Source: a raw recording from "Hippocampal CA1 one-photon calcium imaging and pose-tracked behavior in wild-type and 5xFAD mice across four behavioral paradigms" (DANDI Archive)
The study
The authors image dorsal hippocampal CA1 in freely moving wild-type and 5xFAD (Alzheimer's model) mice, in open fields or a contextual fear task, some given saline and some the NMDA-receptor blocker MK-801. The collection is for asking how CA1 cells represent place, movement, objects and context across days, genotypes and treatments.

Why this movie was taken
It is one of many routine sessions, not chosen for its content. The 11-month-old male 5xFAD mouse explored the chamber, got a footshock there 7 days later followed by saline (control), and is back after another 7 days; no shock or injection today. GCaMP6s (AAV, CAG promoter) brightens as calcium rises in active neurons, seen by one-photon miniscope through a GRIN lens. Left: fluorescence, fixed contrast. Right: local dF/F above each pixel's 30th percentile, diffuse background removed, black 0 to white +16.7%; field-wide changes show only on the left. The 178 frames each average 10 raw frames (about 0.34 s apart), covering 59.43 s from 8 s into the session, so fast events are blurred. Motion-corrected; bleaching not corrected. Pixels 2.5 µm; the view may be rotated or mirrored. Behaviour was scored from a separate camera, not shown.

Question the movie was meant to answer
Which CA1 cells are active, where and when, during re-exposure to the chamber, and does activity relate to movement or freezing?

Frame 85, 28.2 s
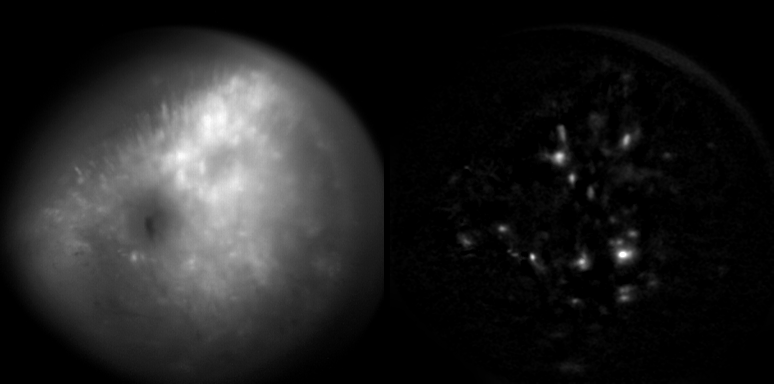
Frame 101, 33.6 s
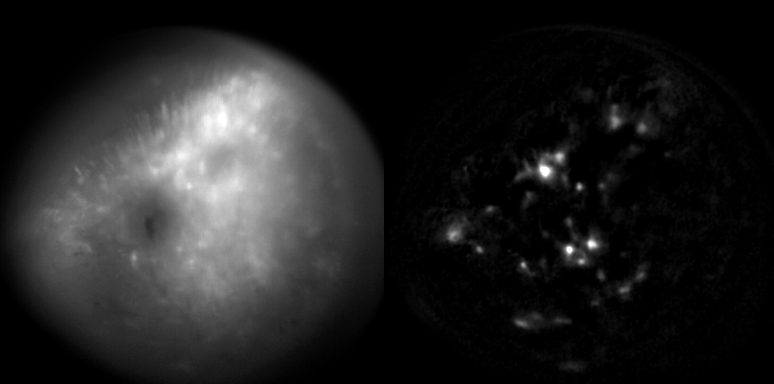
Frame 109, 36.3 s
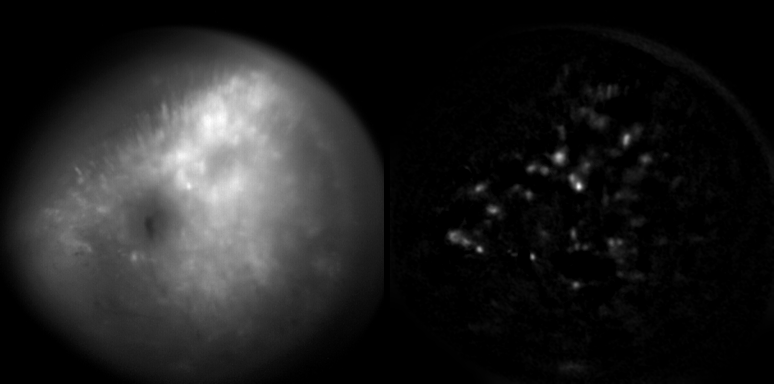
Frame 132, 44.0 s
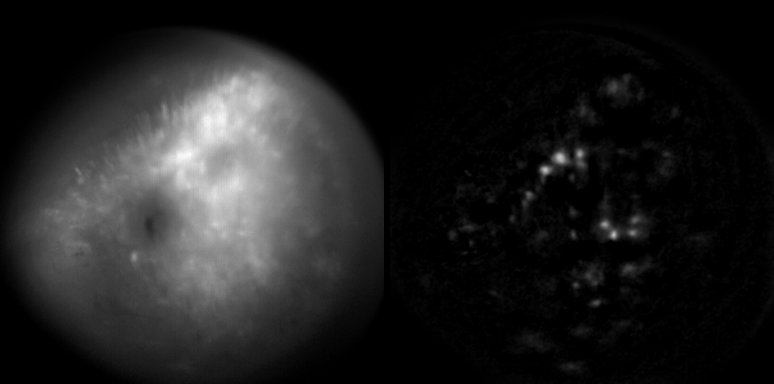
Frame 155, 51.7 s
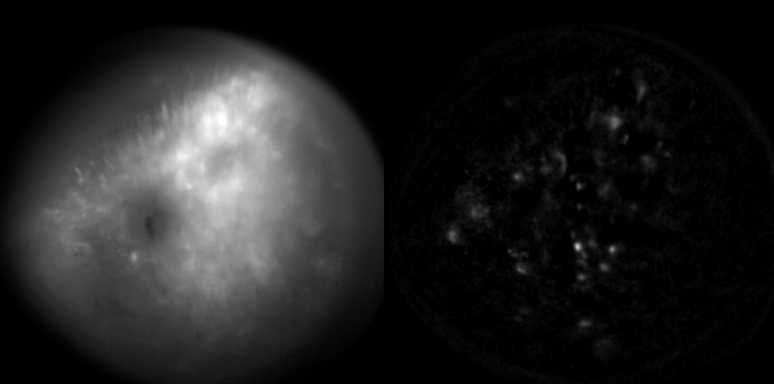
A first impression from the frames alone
One cell switches on abruptly and holds raised calcium for over 20 s. It appears within about 0.6 s at 21.2 s and stays lit through the long freeze and several later movements, losing only about a fifth of its raw contrast by 44 s and most of it by 51.7 s, while other cells halve in 1 to 3 s. It starts during the recurring neighbour's 19.5 s silence but persists after that neighbour resumes, so it is not tied to freezing alone. Candidates: tonic interneuron, place cell of a lingering mouse, persistent firing, or faulty calcium clearance in a 5xFAD neuron.

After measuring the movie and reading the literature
Hippocampal cell switches on, stays lit 30 seconds
In one freely moving Alzheimer's-model mouse, 1 of 132 imaged hippocampal sites jumped to high calcium within about 0.7 seconds and took some 30 seconds to return to normal, and 1 of 138 sites did much the same two weeks earlier, before any shock; why is unknown.

No test available here can say whether this cell was firing throughout, so the cause is untested. What is seen is solid but rare: 1 of 132 picked sites in this movie, 1 of 138 in the same mouse two weeks earlier, and 0 of 481 in four other mice show an abrupt, smooth plateau; none of 751 does in time-reversed data. The rule was set after seeing both events, so the counts are descriptive.

The cell was quiet for 21 s, rose in two frames at 21.2 s, lost a quarter of its height by 44 s and reached baseline by 53 s, in the fixed-contrast panel as well. A neighbour halves in under 2 s. Could processing have made it? The baseline-subtracted panel could not, since the left panel agrees. Drift is below 0.1 px, and only 2 of 132 sites step up and none down at onset, which speaks against a focus jump. Averaging 10 raw frames could blur fast bursts into a smoother line, but cannot create 25 s of elevation from 1-3 s transients. The one-minute excerpt hides how often it recurs. After 43 s, neighbours contaminate the footprint, so the end is less certain than the start.

The onset is as fast as local neuronal transients, which favours a neuron over glia. The accelerating fall favours a drive that stops, or a saturated indicator, over plain slow clearance. Against firing: a linear sensor would need about 100 events/s to look so smooth; a saturated one needs about 3, but this cell is dimmer than its neighbour's peaks, so saturation is assumed. I put sustained firing at about 45%, slow clearance or overload at 25%.

The earlier session's plateau preceded any shock and spanned movement, with no freezing difference, so neither shock nor freezing is needed for that event. In the main movie the mouse froze 85% of the plateau, and a weak negative relation to motion (r -0.63, 10 bins) is not excluded. Position is unknown, so place coding stays open. Nothing supports a disease cause: three other 5xFAD mice and the single wild type, treated with MK-801 a week before, show none under this rule, though F20 has slower, partly clipped 20 s events.

No source paper exists. The nearest paper opened is PMC7072216, persistent firing over 30 s in 23% of mouse CA1 cells in slices under carbachol. What is left as new is a spontaneous calcium event of that length in one behaving mouse, not found in print in nine searches.

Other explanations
1. Slow clearance or calcium overload in one sick or over-expressing neuron, about 25%. For: smoothness, slow sag, no re-rise. Against: accelerating fall and return to baseline. A disease cause is untested: 2 events, both in one 5xFAD mouse, 0 in 3 other 5xFAD mice and 0 in 1 wild type (MK-801 a week earlier).
2. Tonic interneuron: a subtype of the lead, not a separate share. For: smoothness, 25 µm footprint against 20-22 µm. Against: 21 s of silence before; the S1 cell measures only 19 µm; no marker.
3. Astrocyte, about 15% (CAG also expresses in glia, established knowledge). For: single long smooth event, wide faint halo. Against: rise complete in about 0.7 s; astrocyte soma rises usually take seconds.
4. Place cell in a lingering animal, about 10%. For: 85% freezing during this plateau, position unknown. Against: no separate transients at this time resolution, unlike the wild-type cell at (236,209); S1 plateau spans movement.
5. Freezing signal: not supported. Residuals in freezing and moving differ by 0.24 of about 18, but only 9 moving frames; the -0.63 correlation with motion over 10 bins points the other way, so a weak link is not excluded.
6. Focus shift, drift or display artefact, under 5%: 0 of 132 sites step down at onset.

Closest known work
Nearest: PMC7072216 (passages opened): mouse CA1 pyramidal cells in slices with carbachol fire persistently, 23% for over 30 s. Same time scale; differs in being slice, drug-dependent and electrical. Left as new: a spontaneous calcium event of that length, from silence, in a behaving mouse, with firing not shown.
PMC12714023 (passages opened): CA1 slices under carbachol and synaptic blockade, decaying firing, time constants 1.1-49.3 s. Same scale; in vitro.
PMC3952511 (passages opened): barrage firing in interneurons, 47.6 ± 26.3 s in CA1 slices, 35.7 ± 10.9 s in anaesthetised neocortex. Same scale; needed hundreds of evoked spikes, whereas P was quiet before.
PMC11265795 (passages opened): AAV-GCaMP plateau-like microwaves, 200-300 µm and moving. Differs: P is one stationary source.
PMC12405281 (passages opened): 5xFAD CA1 one-photon fear conditioning; passages give network event measures, no single-cell plateaus.
PMC11719922 (passages opened): miniscope review; cites 5xFAD rate and tuning changes.

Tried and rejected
First all-pixel plateau search gave no output. The second found 1 forward and 0 time-reversed in each F04 movie but was non-specific in F20 (19 forward, 21 reversed), F34 (6, 5) and F01 (1, 1), so a stricter per-site rule replaced it. That rule was written after seeing both F04 events, so its counts describe and do not test significance; 10-19 sites per movie are clipped, and abrupt-onset criteria may miss slower plateaus such as F20 (79,229), about 20 s and partly clipped. Half-width ranking alone mixes plateaus with repeated bursts. The link to the neighbour's silence is one coincidence and was dropped.

